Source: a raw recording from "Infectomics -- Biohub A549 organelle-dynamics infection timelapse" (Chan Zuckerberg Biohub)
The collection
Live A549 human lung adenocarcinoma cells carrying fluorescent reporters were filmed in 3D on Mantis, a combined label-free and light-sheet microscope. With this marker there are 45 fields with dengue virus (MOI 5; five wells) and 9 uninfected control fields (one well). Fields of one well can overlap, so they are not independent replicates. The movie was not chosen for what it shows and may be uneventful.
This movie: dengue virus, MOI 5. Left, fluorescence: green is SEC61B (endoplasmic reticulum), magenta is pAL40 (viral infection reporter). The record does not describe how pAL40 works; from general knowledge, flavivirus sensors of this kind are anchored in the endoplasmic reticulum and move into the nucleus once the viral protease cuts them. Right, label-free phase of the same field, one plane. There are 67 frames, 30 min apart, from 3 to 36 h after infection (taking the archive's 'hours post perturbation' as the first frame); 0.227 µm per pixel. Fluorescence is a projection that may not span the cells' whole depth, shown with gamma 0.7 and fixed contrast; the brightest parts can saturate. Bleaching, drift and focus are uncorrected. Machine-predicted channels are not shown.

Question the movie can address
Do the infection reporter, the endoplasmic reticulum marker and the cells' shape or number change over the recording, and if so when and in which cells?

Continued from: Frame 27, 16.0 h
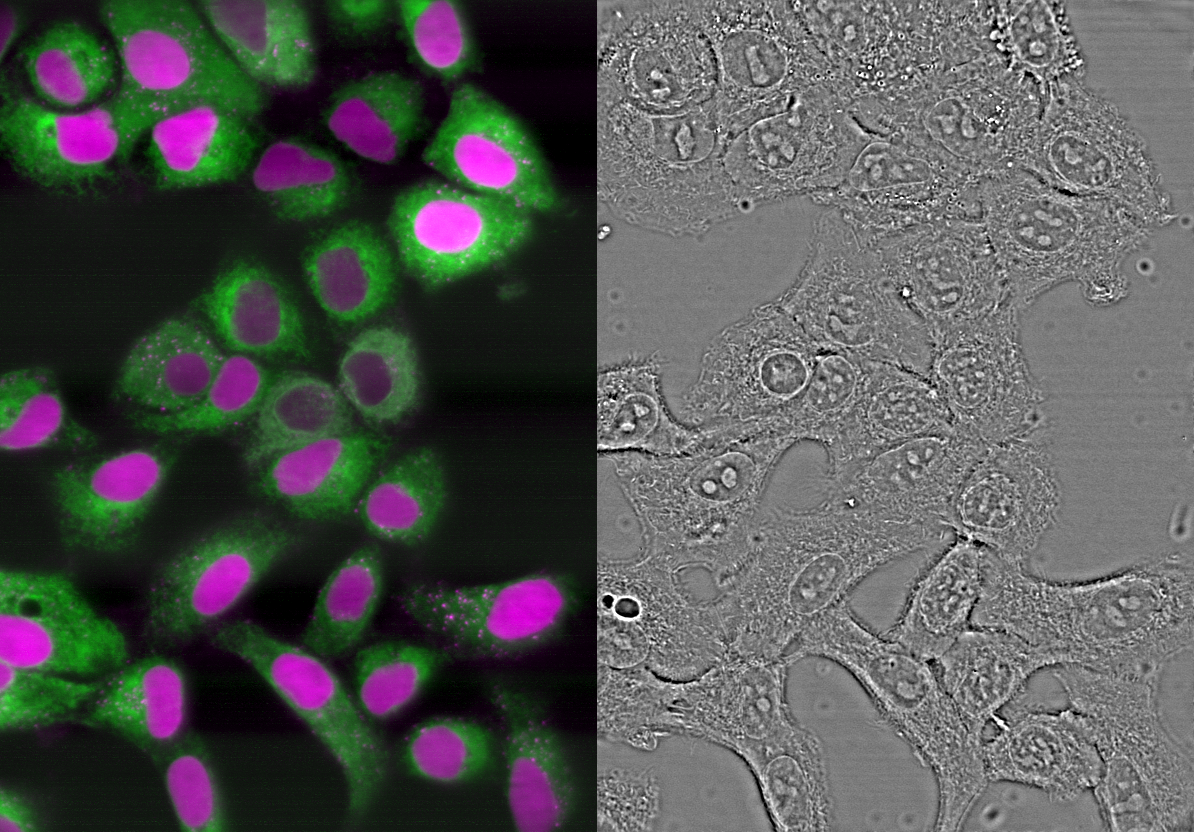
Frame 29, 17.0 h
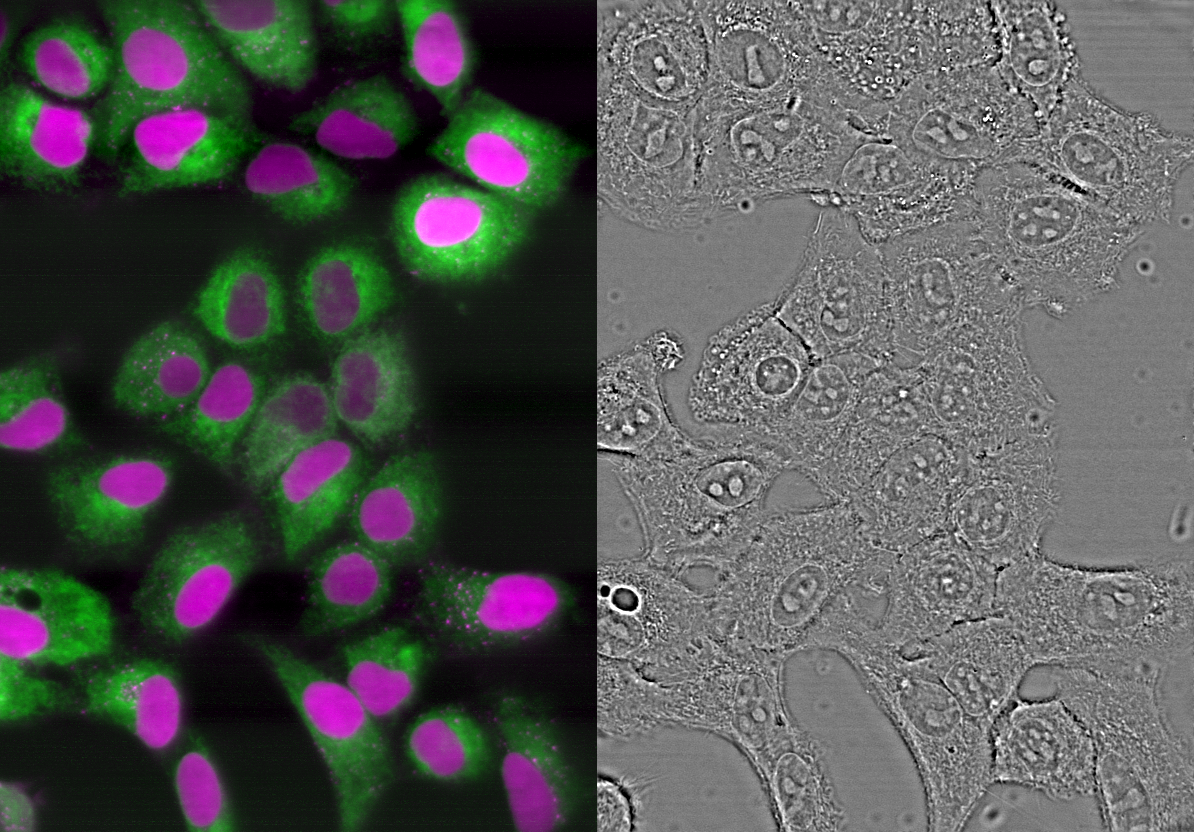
The sister cells from the dim-nucleus mother finish re-forming their nuclei and flatten without switching to the bright-nucleus state. By 17.0 h their nuclei are larger and carry slightly more pAL40, but remain far dimmer than most neighbours while reporter persists in their cytoplasm. The small rise could be import of a little cleaved sensor or simply nuclear growth. The two cells above them, born at 14.5 h, have nuclei almost as dim, but their nuclear pAL40 is about six times that in their nearly empty cytoplasm. They probably hold little reporter, most of it already cut, so a dim nucleus does not by itself mean an uninfected cell.

The cell at the top edge also gains nuclear pAL40, fitting further asynchronous release, although it is cut off by the field boundary. At the central group's left edge, the puncta-rich cell and its brighter neighbour become separate, each with its own SEC61B-marked ER. The inner cell is therefore either leaving its host's daughter or had only lain over it. A narrow reporter-positive cell in the lower group flattens and its nucleus broadens, closing a gap.

A cell in the lower-left corner rounds by 17.0 h, with reporter spread among its ER, so it is probably entering mitosis. Interphase ER shows no clear collapse.

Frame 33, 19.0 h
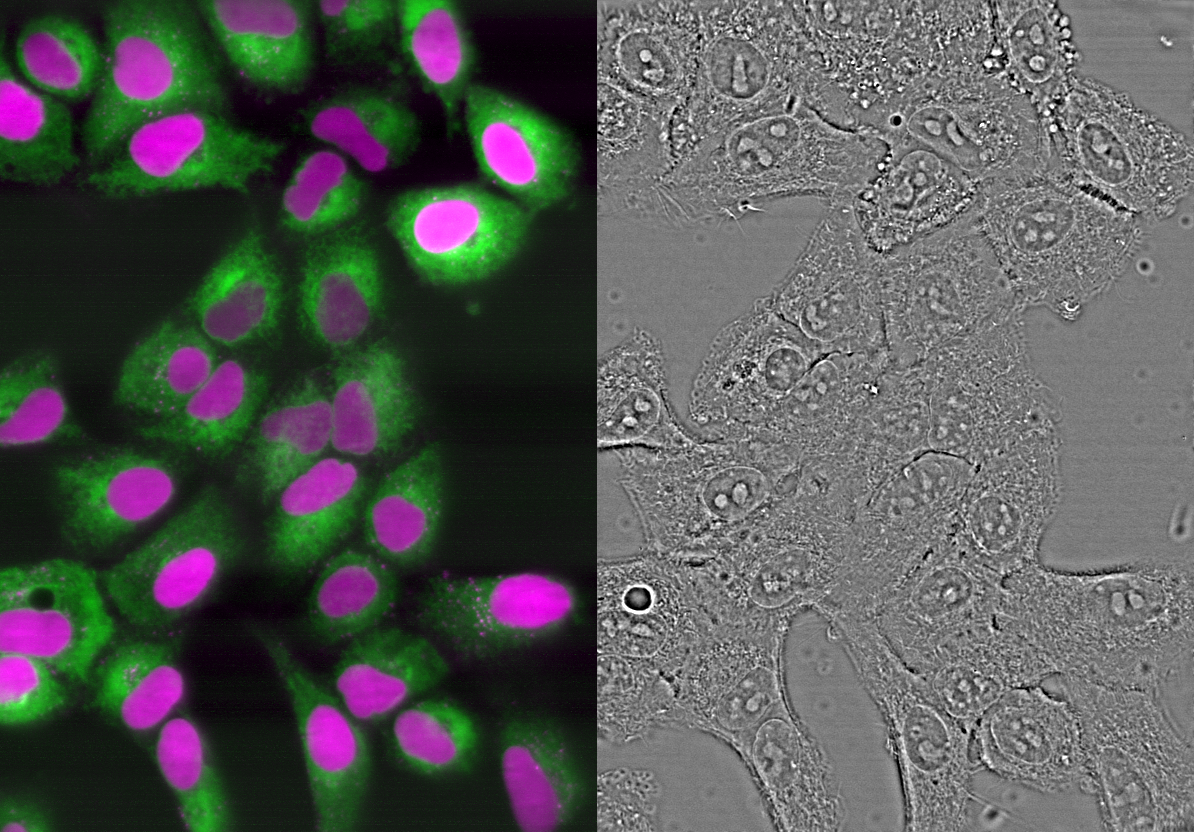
The two sisters of the dim-nucleus mother now begin to accumulate nuclear pAL40. Both nuclei brighten step by step from 17.5 to 19.0 h, more strongly in the right one, whose cytoplasm looks relatively less reporter-rich. Their signal nearly doubles in two hours, which is larger than the slight rise after mitosis and fits delayed sensor cleavage in both sisters, so the mother may have been infected slowly rather than uninfected; continued import or nuclear thickening could contribute. The nucleus of the puncta-rich cell at the group's left edge brightens too, approaching its neighbour's. The two cells above keep low but mostly nuclear pAL40 at a steady level, so the rise is not a field-wide imaging change.

At the left edge, near the bottom, one cell passes through mitosis. It is rounded with reporter dispersed through its cytoplasm at 18.0 h, has a small, irregular reporter-positive nucleus at 18.5 h, and by 19.0 h has spread, with a larger, bright nucleus. Any sister lies outside the field. The lower-left corner cell flattens from 17.5 h, but its division was not seen.

The puncta-rich cell and its neighbour press together again as gaps in the sheet close. SEC61B-marked ER stays spread, without collapse, and no death is visible.

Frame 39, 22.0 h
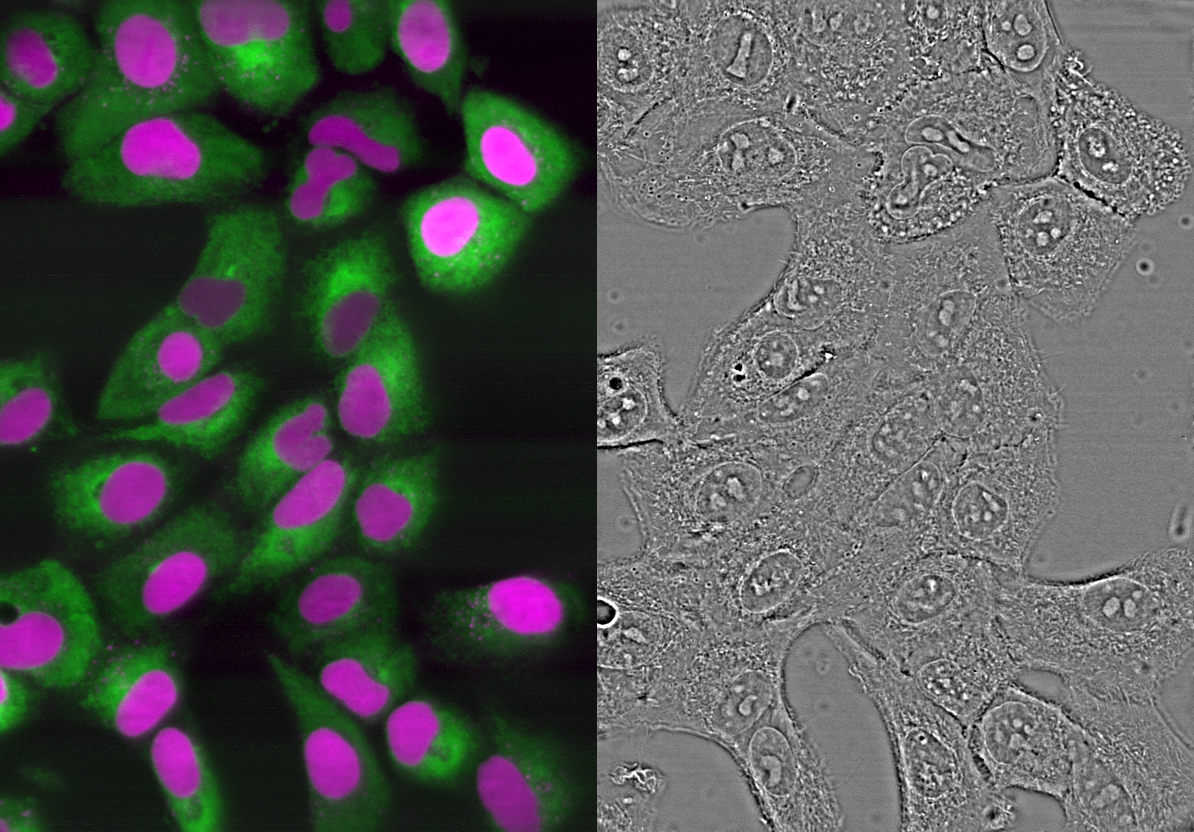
No cell visibly divides between 19 and 22 h, after many mitoses since 3.5 h. This may be a lull after a partly synchronous wave rather than viral arrest. The sisters of the dim-nucleus mother complete a clearer shift of pAL40: their nuclei stand out further while the cytoplasmic haze fades, especially in the left sister. Reporter moving out of the cytoplasm supports delayed sensor cleavage better than nuclear brightening alone. The two cells above keep dim nuclei, and the left one dims a little as it spreads toward the upper cluster. Their cytoplasm holds almost no pAL40, so they are not storing uncut sensor; they probably carry little reporter, most of it already nuclear, and the left cell is now losing it.

Several nuclei now deform. The left sister's nucleus develops a notch by 20.5 h that deepens, and one of the two sisters born right of the upper cluster at 14 h has a nucleus that folds against its partner's. ER or the centrosome region pressing inward, or crowding, could do this. In a cell at the top edge, SEC61B-marked ER gathers into a bright patch beside the nucleus, clearest from 21.5 h. This may be early ER remodelling, but local thickening is equally possible. ER elsewhere stays spread, and no death is evident.

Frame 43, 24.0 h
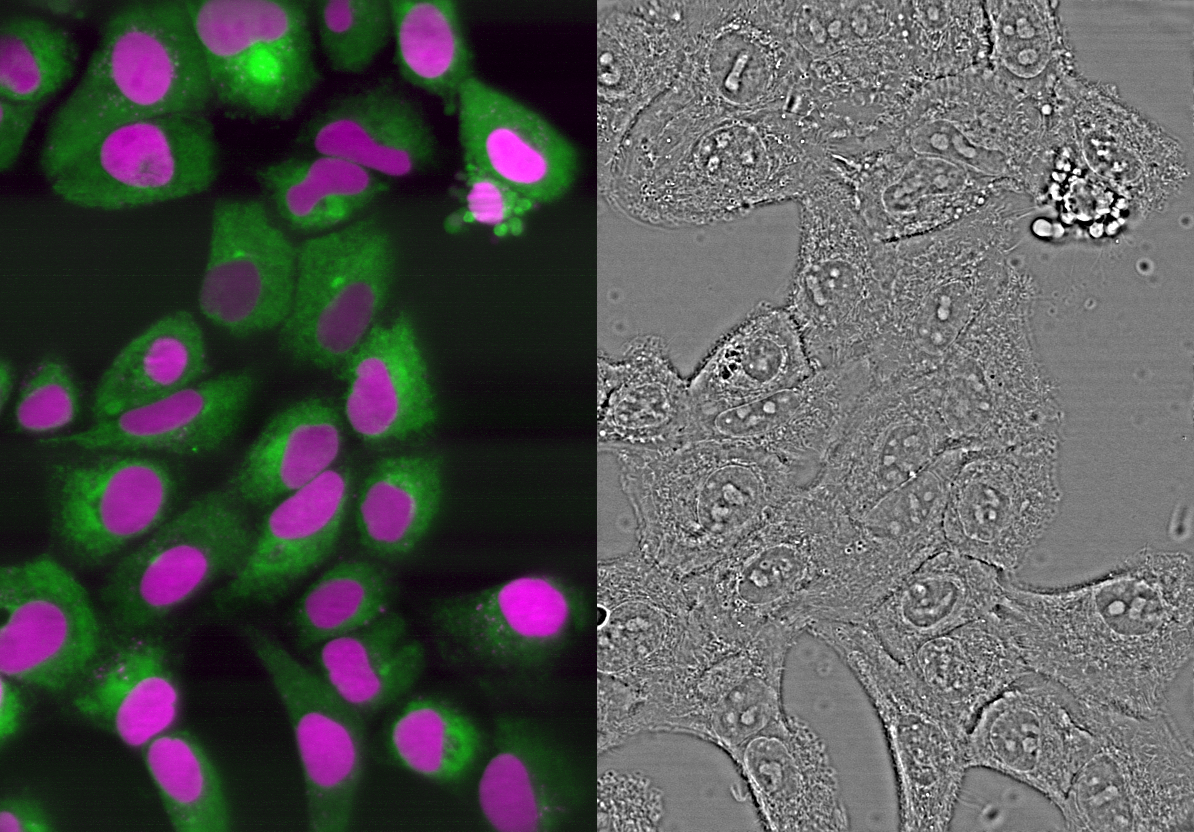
A reporter-bright cell right of the upper cluster abruptly dies, the first clear death here. It is one of the two daughters born there at 13.5 h. At 23.5 h it is still spread with an intact nucleus; by 24.0 h it has shrunk into a cluster of SEC61B-containing blebs around a compact, pAL40-positive nucleus. This looks like apoptosis, and its strong nuclear pAL40 makes viral stress a plausible trigger, but one death cannot show cause. Its equally bright sister stays attached.

Division has not stopped: another left-edge cell, higher up than the one that divided at 18 h, disperses nuclear pAL40 at 22.5 h, rounds at 23.0 h, and has a small reporter-positive nucleus by 23.5 h, ending the lull.

The top-edge cell's ER condenses further into a compact, bright patch against its nucleus, favouring real reorganisation over slow thickening. Yet both dim-nucleus cells also carry small SEC61B-bright spots, so local ER concentration is not specific to reporter-bright cells. The notch in the left sister's nucleus largely smooths out by 24.0 h, so that deformation was reversible. ER elsewhere stays spread.

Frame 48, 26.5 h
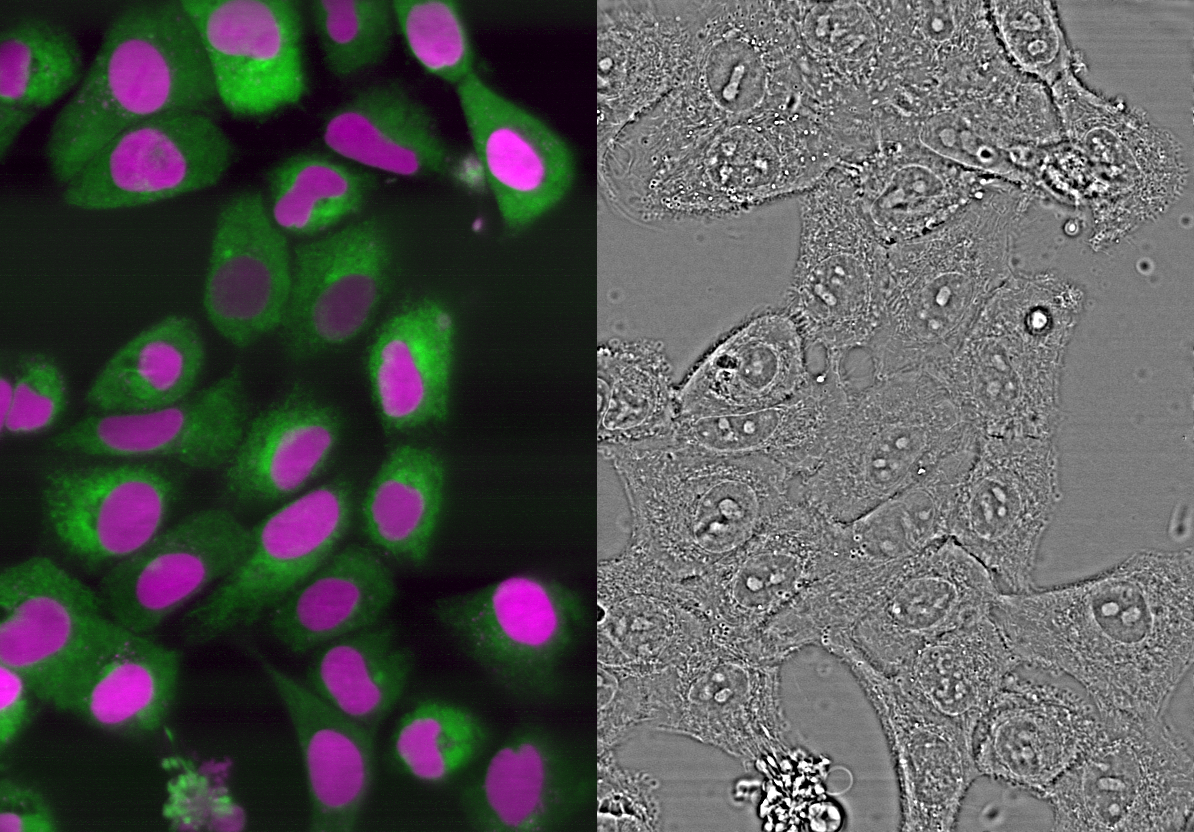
A second reporter-bright cell dies, so death is no longer a single event. The lower of two touching cells near the bottom edge, a daughter of the migrating cell that divided at 11 h, is still attached with an intact nucleus at 25.5 h; by 26.0 h it is a cluster of SEC61B-containing fragments beside a compact pAL40-positive body. Such rapid fragmentation fits apoptosis. Both dying cells had strong nuclear pAL40, but so do most survivors, so infection remains only a plausible cause.

The first dead cell's nucleus breaks into several reporter-positive bodies by 24.5 h. Its debris then scatters and loses fluorescence as it gathers over the surviving sister, which may be engulfing some of it.

The top-edge cell's compact ER patch loosens from 25.5 h and becomes broad, bright ER by 26.5 h, so the earlier condensation was reversible rather than progressive collapse. The two sister cells right of the upper cluster, whose folded nuclei had pressed together, move apart. The two dim nuclei fade slowly, and their cytoplasm is almost empty of pAL40. This looks like loss of an already nuclear reporter, through turnover, lower expression or bleaching, rather than a lack of cleavage. No new mitosis is evident.

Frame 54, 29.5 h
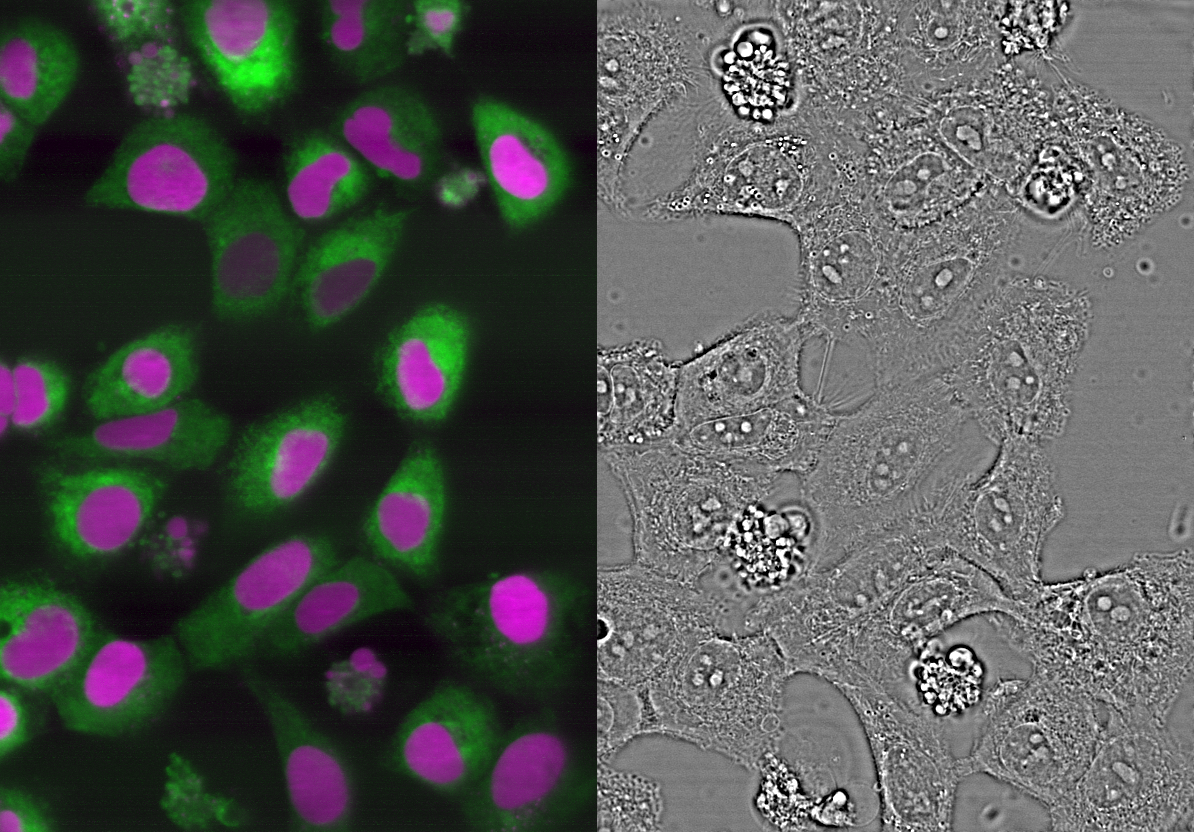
Death now accelerates: four more attached cells break apart within about two hours, compared with two over the whole recording before. The cell at the top edge above the first dead cell's sister goes by 28.0 h, the upper partner of the upper-left pair by 28.5 h, a lower-central cell by 29.0 h and another below it by 29.5 h. Each still looks spread with an intact nucleus shortly beforehand, then becomes a cluster of SEC61B-containing blebs with dimmer pAL40-positive nuclear bodies. The last cell's nucleus shrinks and indents at 29.0 h, just before fragmenting. This speed and blebbing fit apoptosis.

All four had bright nuclear pAL40, as expected if virus drives these deaths, but many bright cells survive. The two surviving dim-nucleus cells do not serve as an uninfected comparison, because the little reporter they hold is also mostly nuclear. The scattered sites suggest each cell reaches its own threshold rather than death spreading between neighbours.

Survivors show no general ER collapse, although the top-edge cell again concentrates ER beside its nucleus. No mitosis is evident.

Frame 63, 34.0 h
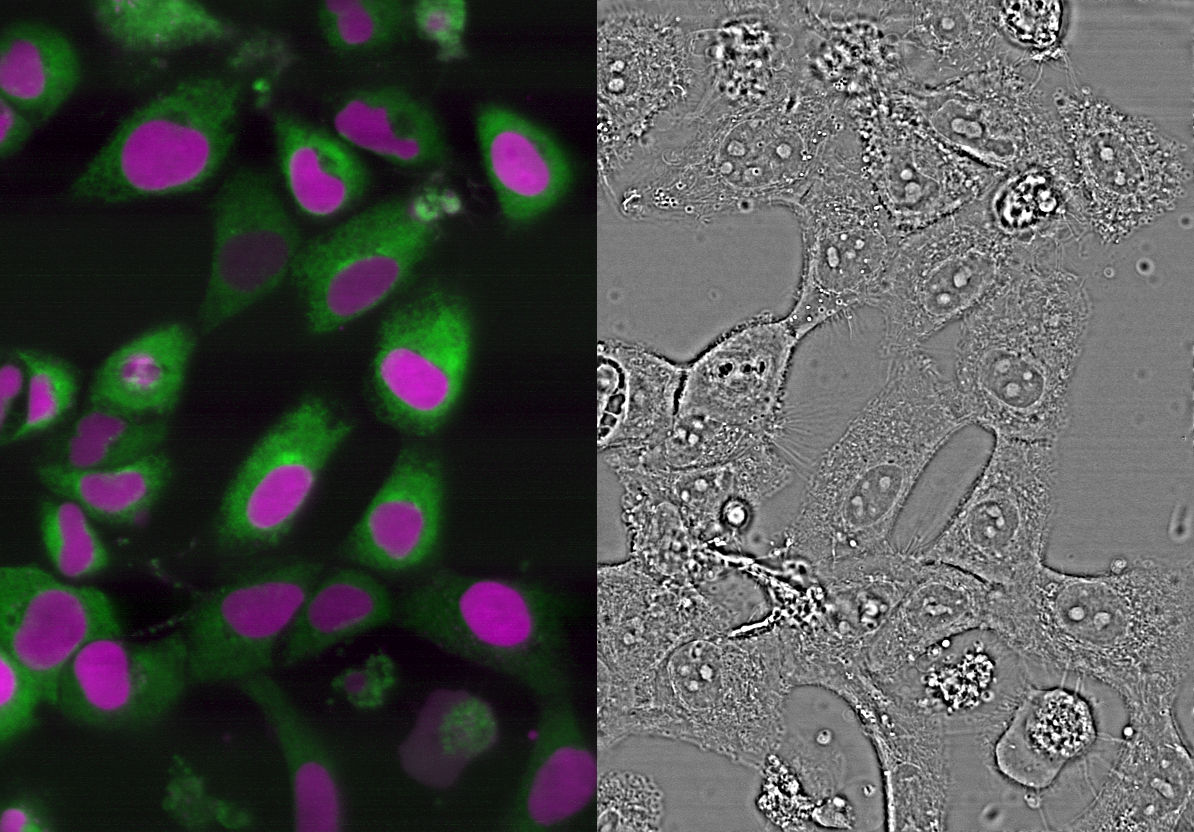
Division and death now run side by side. The slender cell whose nucleus gained pAL40 first, still a single bright cell about 24 h later, finally divides. It rounds at 30.0 h as its reporter disperses, is a dim sphere at 31.0 h, is two round daughters at 31.5 h, and by 32.0 h the daughters are spread with bright nuclei. Early, probable sensor cleavage therefore neither killed this cell quickly nor blocked its mitosis. The sphere's dimness probably reflects rising out of the imaged depth.

The top-edge cell that repeatedly concentrated its ER fragments by 30.5 h, making that ER change a possible sign of stress. A lower-right cell dies differently: intact at 31.0 h, by 31.5 h it has rounded, with pAL40 spread outside its contracted ER and a shrunken nucleus. At 34.0 h a smooth, swollen membrane still surrounds it without division. This suggests lytic, necrosis-like death, though failed mitosis is possible.

Of the two dim-nucleus cells, the right one roughly doubles its nuclear pAL40 from 29.5 to 34 h, while the left keeps fading. New synthesis with rapid cleavage could explain the rise. At 34.0 h, the nucleus of the once puncta-ringed inner cell turns patchy, perhaps entering mitosis. Most survivors keep spread ER.

